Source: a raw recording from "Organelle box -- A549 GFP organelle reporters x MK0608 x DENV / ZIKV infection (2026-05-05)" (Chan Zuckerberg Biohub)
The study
Live human A549 lung adenocarcinoma cells carrying one GFP organelle marker and one mCherry virus reporter were imaged in 3D every 6 h on a spinning-disk confocal, with or without dengue or Zika virus, and with MK-0608 (an inhibitor of viral genome replication) or its solvent DMSO.

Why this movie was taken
It is one of 16 fields of well F2, uninfected with DMSO, a control for the Zika-infected and MK-0608 wells. Top left: GFP-TOMM20, mitochondrial outer membrane (maximum projection, perhaps not the full cell depth). Top right: label-free phase, one plane. Bottom left: mCherry pAL17, a Zika translocation sensor; from general knowledge, such sensors are anchored in the endoplasmic reticulum and enter the nucleus once cut by the viral protease. Bottom right: merge, GFP green, mCherry magenta. Four frames, at 0, 6, 12 and 18 h after the first; 0.353 µm per pixel. Fluorescence is reduced in size, with gamma 0.7 and fixed contrast; bright parts can saturate. Bleaching, drift and focus are uncorrected. Cells can move, divide or detach unseen between frames. The field was not chosen for what it shows.

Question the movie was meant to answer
Without virus, how do the cells, their mitochondria and the sensor's distribution look over 18 h, and does anything change?

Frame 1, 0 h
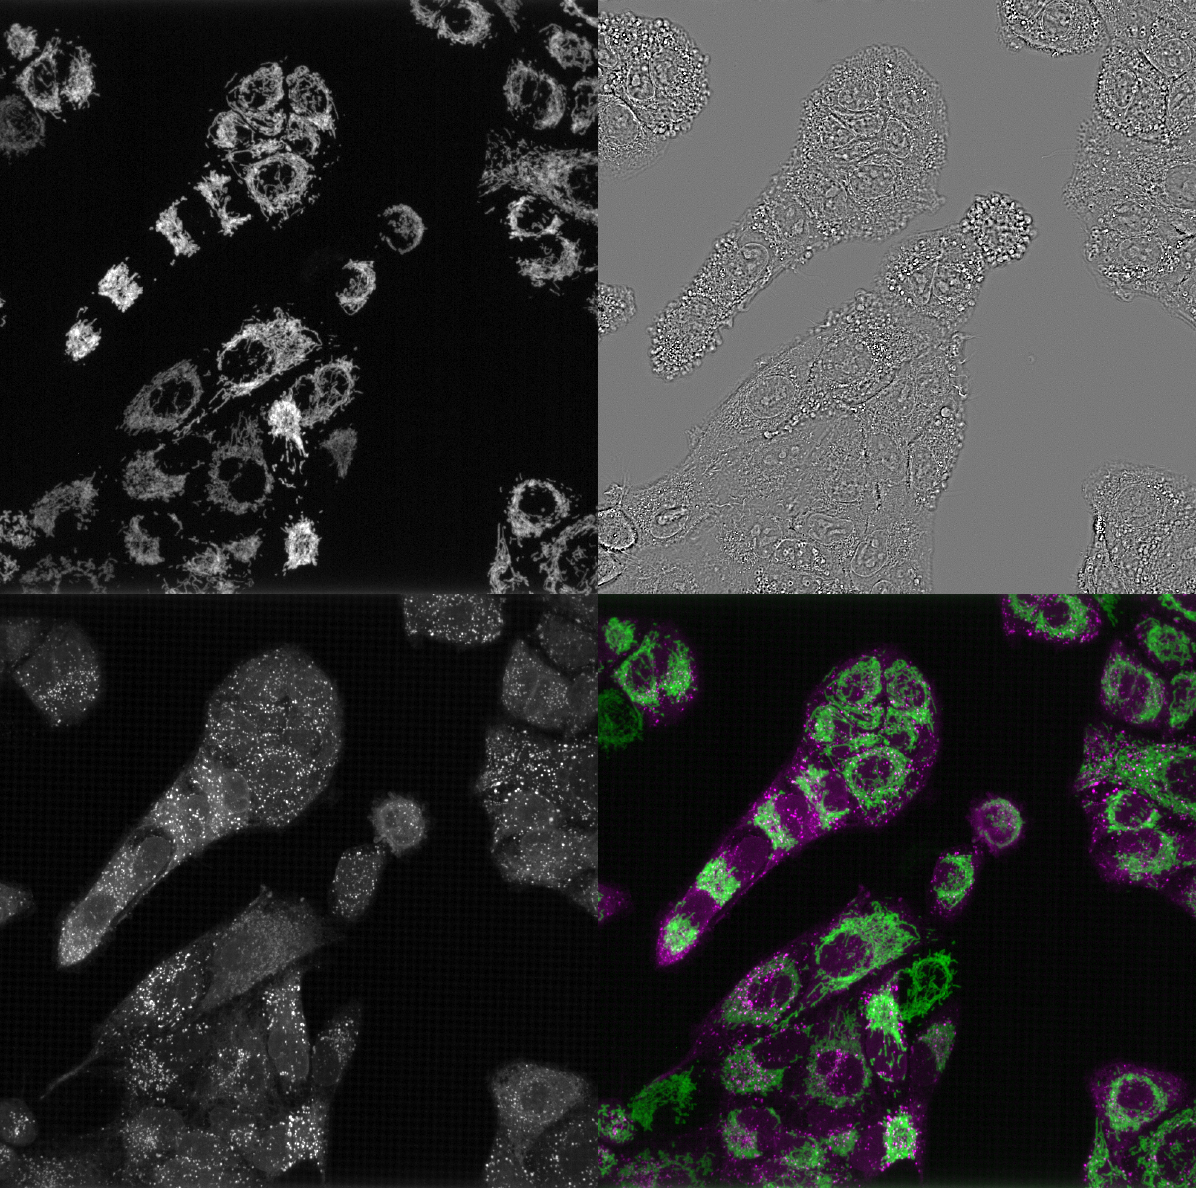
A549 cells are lung-derived epithelial cancer cells that stay attached to their neighbours and grow as islands, as they do here, covering a little under 60% of the field with bare substrate between the groups. Their mitochondria, outlined by TOMM20, normally fuse, divide and travel along microtubules, so network shape gives a readout of cell state. The pAL17 sensor should stay tethered to the ER until Zika protease cuts it and frees mCherry to enter the nucleus. With neither virus nor inhibitor, this well shows how much cells and sensor change on their own.

At the start most cells look healthy: well-spread cells hold thread-like mitochondria around dark nuclei, while in the narrow strand that trails from the rounded island the mitochondria are packed into dense clumps between nuclei, probably because the cells are confined there. One rounded, granular cell at the tip of the lower sheet could be entering division, stressed or detaching.

The sensor gives a diffuse cytoplasmic signal plus many bright puncta. Many nuclei show as smooth ovals, but typically at about two thirds of the signal in the surrounding cytoplasm, and none is strongly filled, consistent with mostly uncut sensor. The puncta are unlikely to be plain ER; they may be lysosomes, where mCherry resists acid and keeps glowing in other cells [PMC3931630], or aggregates. Expression is uneven: a few TOMM20-positive cells show almost no sensor, and one cell behind the granular one, plain in phase, lacks sensor and nearly lacks TOMM20. Each cell therefore needs comparing with its own baseline.

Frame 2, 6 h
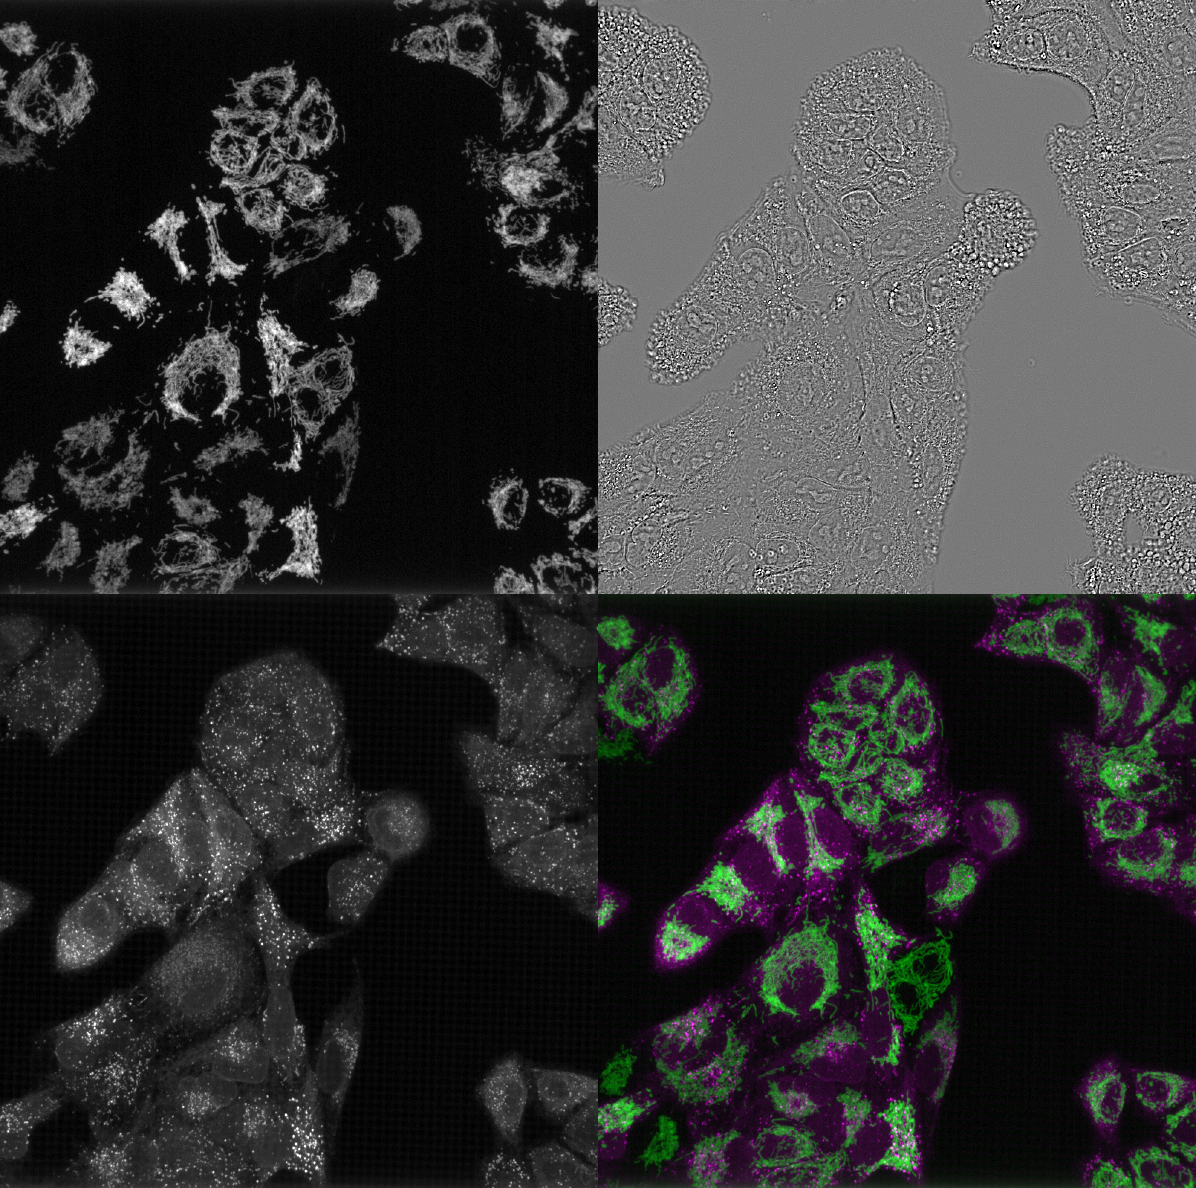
The upper island and the lower sheet have joined: A549 cells crawled into the bare gap and made contact, so the strand now meets the sheet below it, and cells cover about 65% of the field, up from 58%. One sensor-positive cell stretched into a thin bridge with its mitochondria drawn out along it, pressed between neighbours that include cells without sensor. The strand broadened at its base, where the compact mitochondrial clumps became long bands between nuclei. That supports mitochondria fitting the space each cell leaves, although the tip clumps persist.

Cells probably also divided unseen. In the small island at the lower right, one large cell with a single nucleus and mitochondrial ring has been replaced by two smaller cells, each with its own. Where one large cell sat at the base of the rounded island, two smaller ones now lie side by side, though rearrangement is possible there. The granular tip cell is still round, attached and single after 6 h, with mitochondria now to one side of its nucleus; prolonged mitosis is therefore unlikely.

Sensor puncta cluster near nuclei in several cells, as they already did in some at the start, so a general inward movement is not shown. The brightest puncta have become sparser while the diffuse signal is unchanged. No nucleus has clearly filled with mCherry: nuclei stay mostly dimmer than their cytoplasm. The sensor-negative cells remain so. Mitochondria stay largely thread-like, with no widespread fragmentation.

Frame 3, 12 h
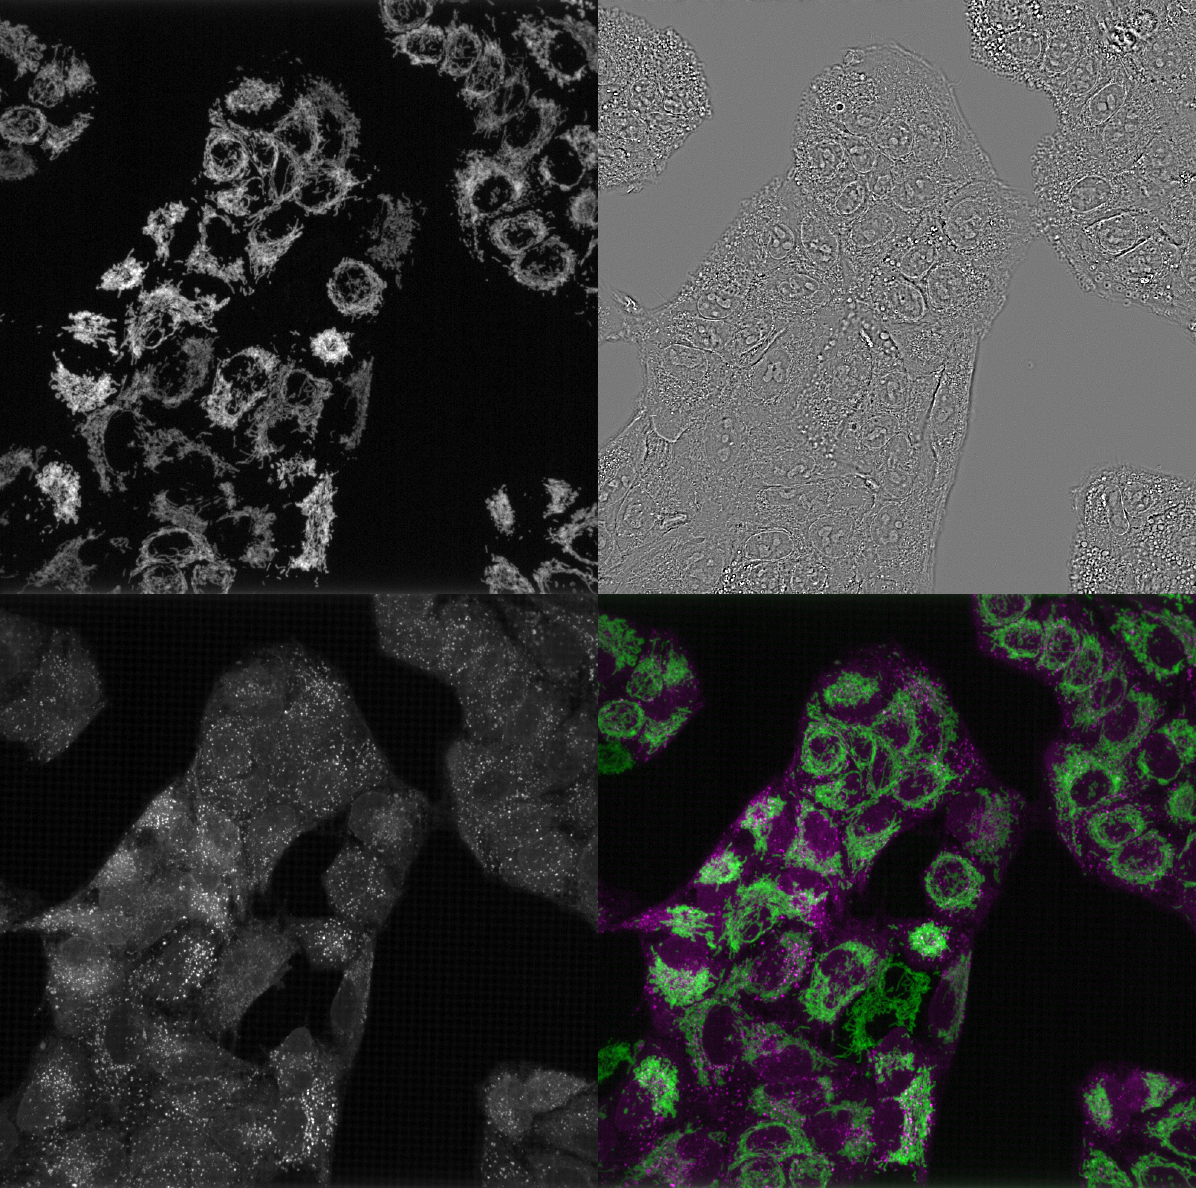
The islands are closing up into one sheet as A549 cells flatten, move into open substrate and make contacts; cells now cover about 70% of the field. The former strand has filled its gap with the lower sheet, and a pointed process from it meets the cell group on its far side. The rounded, granular cell has apparently flattened: its faint mitochondria are spread out, and in phase its thin leading edge now touches the next island. Lasting detachment or death now looks unlikely for it; it was probably only temporarily rounded.

Mitochondria follow these shape changes: a clump beside the neighbouring nucleus has opened into a ring around it, while the stretched bridge cell has probably retracted into a compact cell with bright, dense mitochondria. Some crowded cells show shorter mitochondria, perhaps from fission, but threads persist elsewhere. A small refractile clump in the island to the right may be debris or one dying cell.

Sensor puncta keep dimming, most in the upper and right islands, where bright puncta are down to a quarter to two fifths of their starting density. The field's diffuse mCherry has not fallen, so simple bleaching of the whole sensor does not explain this well; turnover of the puncta, or cell flattening and focus, could. No nucleus clearly fills with mCherry. The sensor-dark gap below the upper island is occupied in phase by non-expressing cells, as before, but now shows two nuclei where there was one, so the reporter-poor cell may have divided or been joined by another.

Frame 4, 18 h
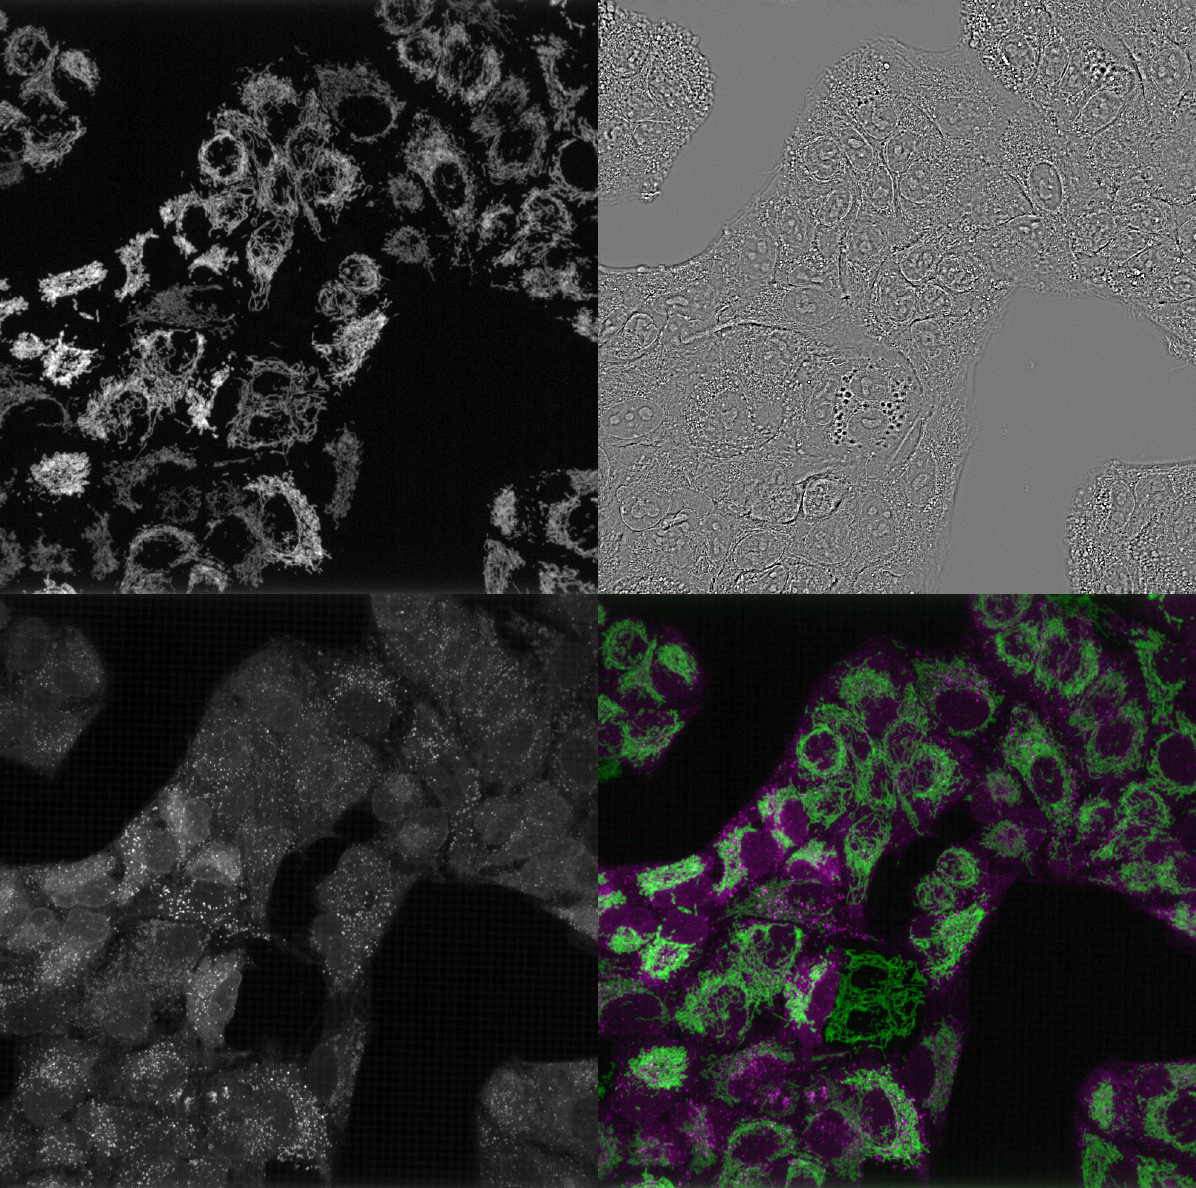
The A549 sheet has broadened its contact with the island to its right into continuous epithelium and spread into open substrate on its left, so cells now cover about 76% of the field. Proliferation probably helps. At the sheet's right edge the ring-shaped mitochondrial network has been replaced by two smaller rings, each around its own nucleus, and the weakly TOMM20-labelled former granular cell by two equally faint neighbours. Both pairs suggest divisions missed between frames, though rearrangement is possible. In the lower sheet two small, rounded, refractile cells lie side by side, with matching faint, radially arranged mitochondria and paired clusters of sensor puncta: probably daughters that have only just separated. The compact bright cell has apparently re-spread along the edge.

The sensor-negative cell keeps long, branched mitochondria in a more open network. Phase shows two nuclei within it, and its network already framed two nuclear gaps at 0 h, so this is a binucleate cell or a close pair and not a new state. Conspicuous perinuclear droplets now appear there; they look dark where nucleoli look bright, which fits watery vacuoles better than lipid unless they are out of focus. A few similar droplets lie in the upper island. Because this well is uninfected, such droplets need not mean infection.

Bright sensor puncta have fallen further and are almost gone from the right island, while diffuse signal holds. Nuclei still show as smooth mCherry ovals, typically about 0.7 of the cytoplasm and in a few cells close to equal, much as at every earlier time. This steady background may be free mCherry, virus-independent cleavage or overlap in the projection, so weak nuclear signal alone would not prove Zika protease activity. Mitochondria show no general collapse.

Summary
A549 cells crawl, flatten, adhere to their neighbours and probably divide while their mitochondria adapt to the space available. Cells covered about 58, 65, 70 and 76% of the field at 0, 6, 12 and 18 h. At 0 h, separate islands held mostly thread-like mitochondria, with compact clumps between nuclei in one narrow strand. By 6 h, cells had bridged the gap to the lower sheet and mitochondria lay stretched along the bridge cell. By 12 h the strand had merged into the sheet, a round, granular cell had apparently spread, and thin processes touched the groups on both sides. By 18 h these contacts were broad. One-to-two cell replacements at 6 and 18 h suggest divisions; mitosis itself was not caught, but one refractile pair at 18 h looks newly separated. The pAL17 sensor stayed diffuse and punctate. Its bright puncta fell steadily, from about 22 to 7 per 1000 µm², most in the upper and right islands, while the diffuse signal held. There was no visible widespread death or mitochondrial collapse.

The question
Largely, for this field. Cells stay attached, islands merge, and individual mitochondrial networks become compact, stretched or open, so mitochondrial shape varies substantially without virus. The sensor's nuclear share shows no lasting rise: in sampled nuclei the median ratio to cytoplasm was 0.65, 0.71, 0.80 and 0.72. In a Zika-infected field of the same experiment, some nuclei fill brightly by 6 h and many by 18 h, the sampled filled ones reaching about three times their cytoplasm or more, so real cleavage stands well clear of this background. What does change without virus is puncta brightness; a second field of this well shows the same fall, so dimming puncta should not be read as infection. Projection, focus, possible bleaching and the lack of a nuclear marker limit precision, and 6 h gaps prevent tracking every cell. This movie alone cannot show MK-0608's effect.

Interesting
First, the sensor-negative cell gains conspicuous perinuclear droplets at 18 h. Phase shows two nuclei there, and TOMM20 framed two gaps from 0 h, so any failed cytokinesis came before filming; a close pair is the alternative. The droplets are dark where nucleoli are bright, which favours vacuoles over lipid, with low confidence. BODIPY, LAMP1 and a membrane dye would test this.

Second, bright sensor puncta occur without infection from 0 h and then dim. mCherry resists acid and persists in lysosomes [PMC3931630], so lysosomal mCherry is plausible, aggregates also; confidence is low. LAMP1 and ER co-imaging, with a lysosomal protease inhibitor, would distinguish them. The nuclear background is also present from 0 h; mCherry expressed alone enters nuclei of uninfected HeLa and HepG2 cells [PMC13399571]. A cleavage-resistant sensor and a nuclear dye would test it.

Third, from 0 h phase shows a cell in a sensor-dark gap where TOMM20 is also nearly absent, with two such nuclei by 12 h, so a few cells probably lack both reporters. Silencing or incomplete selection could explain this; confidence is moderate. Sorting these cells, then measuring transgene DNA and RNA, would separate them.

